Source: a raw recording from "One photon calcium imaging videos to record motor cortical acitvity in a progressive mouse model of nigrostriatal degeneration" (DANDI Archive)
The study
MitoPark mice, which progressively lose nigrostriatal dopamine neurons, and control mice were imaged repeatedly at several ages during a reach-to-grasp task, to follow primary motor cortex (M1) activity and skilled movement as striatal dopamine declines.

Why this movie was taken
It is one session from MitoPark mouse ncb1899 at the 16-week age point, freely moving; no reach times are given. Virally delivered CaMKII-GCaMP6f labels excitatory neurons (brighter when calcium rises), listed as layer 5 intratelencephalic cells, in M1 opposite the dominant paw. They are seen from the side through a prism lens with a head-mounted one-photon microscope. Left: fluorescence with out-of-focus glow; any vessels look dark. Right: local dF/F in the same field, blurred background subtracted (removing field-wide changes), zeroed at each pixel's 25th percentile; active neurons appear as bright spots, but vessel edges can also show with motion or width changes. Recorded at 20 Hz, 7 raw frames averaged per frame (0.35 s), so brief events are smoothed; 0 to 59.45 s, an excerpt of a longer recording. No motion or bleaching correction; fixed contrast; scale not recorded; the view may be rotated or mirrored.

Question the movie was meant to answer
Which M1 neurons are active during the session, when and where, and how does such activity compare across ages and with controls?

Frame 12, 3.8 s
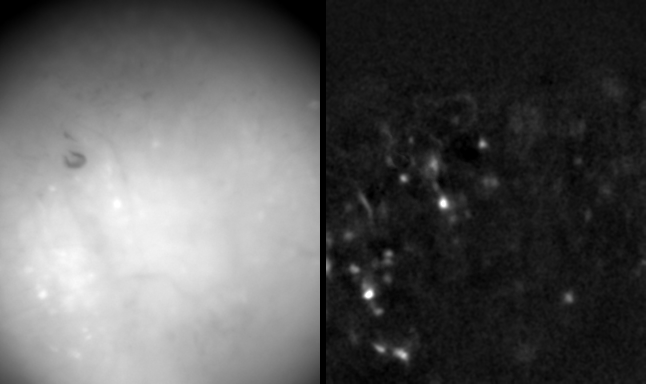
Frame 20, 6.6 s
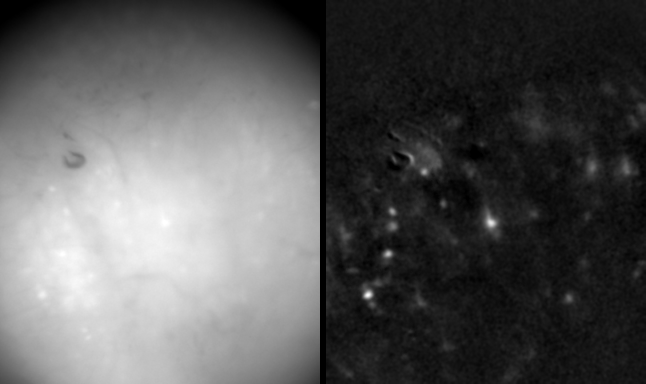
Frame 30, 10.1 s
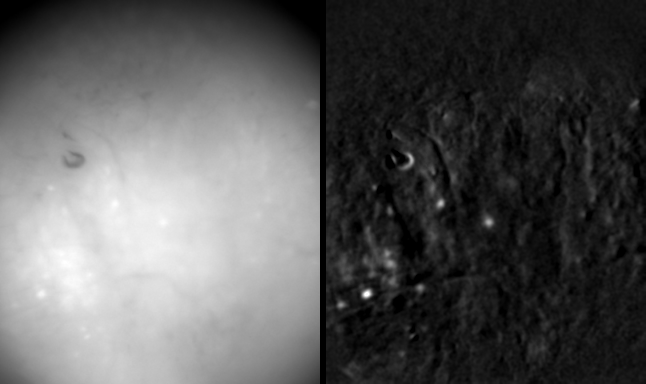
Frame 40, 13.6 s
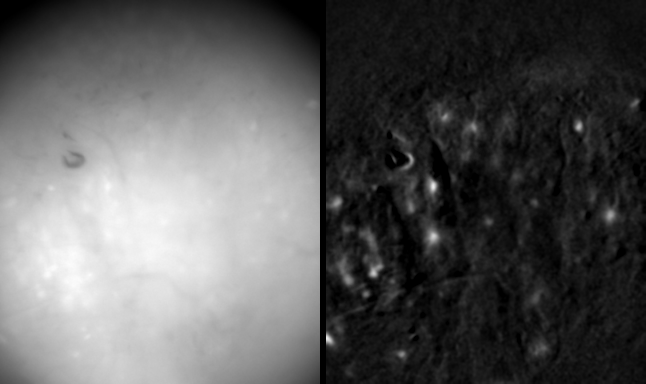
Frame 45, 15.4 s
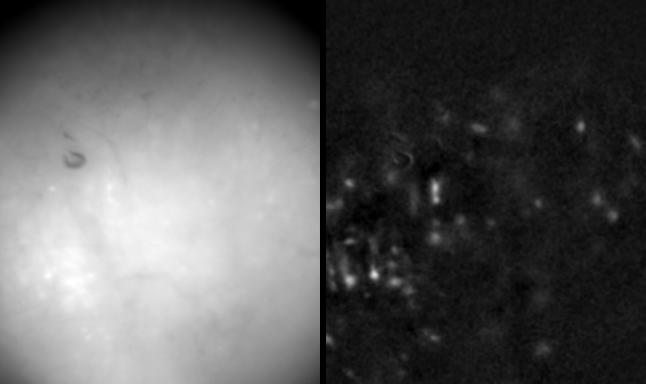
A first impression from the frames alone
The same excitatory neuron gives both short transients and a plateau of 6 s or more. Seen: a compact soma at the same tissue position is bright at about 3-5 s and 8.4 s with decay over about 2 s, then stays near peak from about 36.4 to 42 s, and returns more briefly near 50.7 s. Other cells turn over around it during the plateau, and vessel edges are weak for part of it, so displacement does not explain it. Known: one GCaMP6f burst response decays well within this period. Inference: the cell changes firing mode, perhaps through posture or hold-related drive, persistent recurrent input, or altered excitability. Because the change occurs within one cell, expression level or indicator buffering alone is a less likely cause.

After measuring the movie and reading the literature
A neuron's "plateau" is a bumpy activity bout
One motor cortex neuron lit up briefly three times and once for about eight seconds, but the long glow is bumpy rather than flat, most likely repeated bursts adding up, and the display's brightness ceiling hid the bumps.

One bright motor cortex cell in a one-minute excerpt from a 16-week MitoPark mouse gives three complete brief calcium responses and one long one. That contrast is real: half-maximum durations are 2.8, 2.8 and 2.1 s against 8.05 s, in one compact soma whose image shifts are too small to produce them.

The flat top is not real. The cell reaches white in every frame from 104 to 123 of the right panel, and much of its core is clipped on the left. Using only unclipped pixels, the episode climbs in steps, crests near 36.8 and 38.8 s and again weakly near 42.0 s, with dips between, and stays above 80% of its peak for 2.8 s. A single-hump shape is rejected at p=0.005 using the fit's own error, though not if the noise were 2.0 (p=0.225); never-clipped wing pixels agree and the dips occur in 4 of 4 quadrants. Background around the cell also fluctuates then, so part of the wing's dip is shared.

The missing tests must be named first: no spikes, behaviour or full-rate unclipped record exist here. Two measurements oppose a simple train of separate bursts. Estimated drive falls below 1 in only 3-5 of 19 frames, and the final decay is slower, 3.06 s against 2.40-2.64 s. On the other side, peak drive lies within the range of the 3 short events and mean drive lies below all 3. I conclude that a fluctuating bout of ordinary-sized responses, summed by slow decay, is the best account (about 75%); continuous drive or a mode change remains possible (about 15%). Onsets are clustered (P about 0.003, post hoc), so the bout is probably genuine; its cause is untested. A second cell directly behind cannot be excluded, although event profiles match better than a 1 px displacement would.

Processing matters. Fixed 8-bit contrast produced the flat top; averaging seven frames to 0.35 s hides individual bursts; the one-minute excerpt makes the single long event look exceptional. Blurred-background subtraction does not create it, since the cell is visible in the left panel.

Both kinds of duration also appeared in 14 of 562 automatic regions, in 5 of 6 clips, both controls included, one of them clearly. This does not compare genotypes.

The nearest paper opened is the study's own preprint, PMC13252005: fewer Ca2+ events in MitoPark mice and unchanged event area. Passages read do not discuss durations within a cell; Fig. 2L's traces could not be seen. Only one cell's description is left as new: an ordinary trace, exaggerated by clipping.

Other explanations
1. Change of firing mode or continuous persistent drive: about 15%. For: drive stays above 1 in 14-16 of 19 frames; slower final decay; clustered onsets. Against: dips, and peak drive within the short-event range. Needs spikes or unclipped 20 Hz data.

2. Two neurons at this spot: about 6%. For: one-photon imaging cannot exclude a cell directly behind; fitted centres differ by up to 0.6-0.7 px; rise frames correlate less (0.90-0.97). Against: event-2 vs plateau-decay profile r 0.974, against 0.89 for a 1 px and 0.64 for a 2 px displacement.

3. Motion, focus or vessel artefact: under 2%. Sub-pixel shifts; round soma visible in the raw left panel.

4. Indicator saturation or buffering alone: about 2%. May lengthen every decay and flatten the top, but does not make renewed rises.

5. Posture or hold drive: a cause of the bout under either reading, not a competitor. Untestable here.

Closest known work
- PMC13252005 (opened, passages), nearest: same dataset, indicator, area and cell class; event frequency and AUC. It does not, in the passages read, treat durations within one cell. What is left as new is only a description of one cell's trace.
- PMC11118689 (opened, passages): miniscope M1 event rate and AUC in hemi-parkinsonian rats during single-pellet reaching; no within-cell duration mixture in passages read.
- PMC10601372 (opened, passages): L5a IT neurons in M1 during a lever pull held 0.6 s; head-fixed, two-photon; no multi-second within-cell episodes in passages read.
- PMC5138832 (opened, passages): GCaMP6f slows observed transients compared with faster variants; HEK cells and slices.
- PMC9620742, PMC8906739 (not opened; search abstracts only): movement signals in M1 layer 5 classes.

Summation of bursts in slow calcium indicators is established knowledge; I did not open a paper testing it in this cell type.

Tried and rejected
- Whole-disk trace as proof of a plateau: core pixels clipped.
- Gaussian fit widths and amplitudes: meaningless for clipped profiles; centres only.
- Deconvolution R2: not discriminating.
- My earlier comparison of drive in ring pixels: those pixels are partly clipped, so replaced by the unclipped-pixel fit.
- My earlier statement that the trains are separate transients: not supported, because drive rarely reaches zero.
- Duration survey as genotype comparison: one minute per mouse, uncurated regions, only 20 in ncb1847.
- The 42.0 s crest was not returned by peak finding on the template fit at prominence 4; it rests on the wing trace and a 20 to 24 rise.
- Behaviour alignment and full-session statistics: not possible with these files.

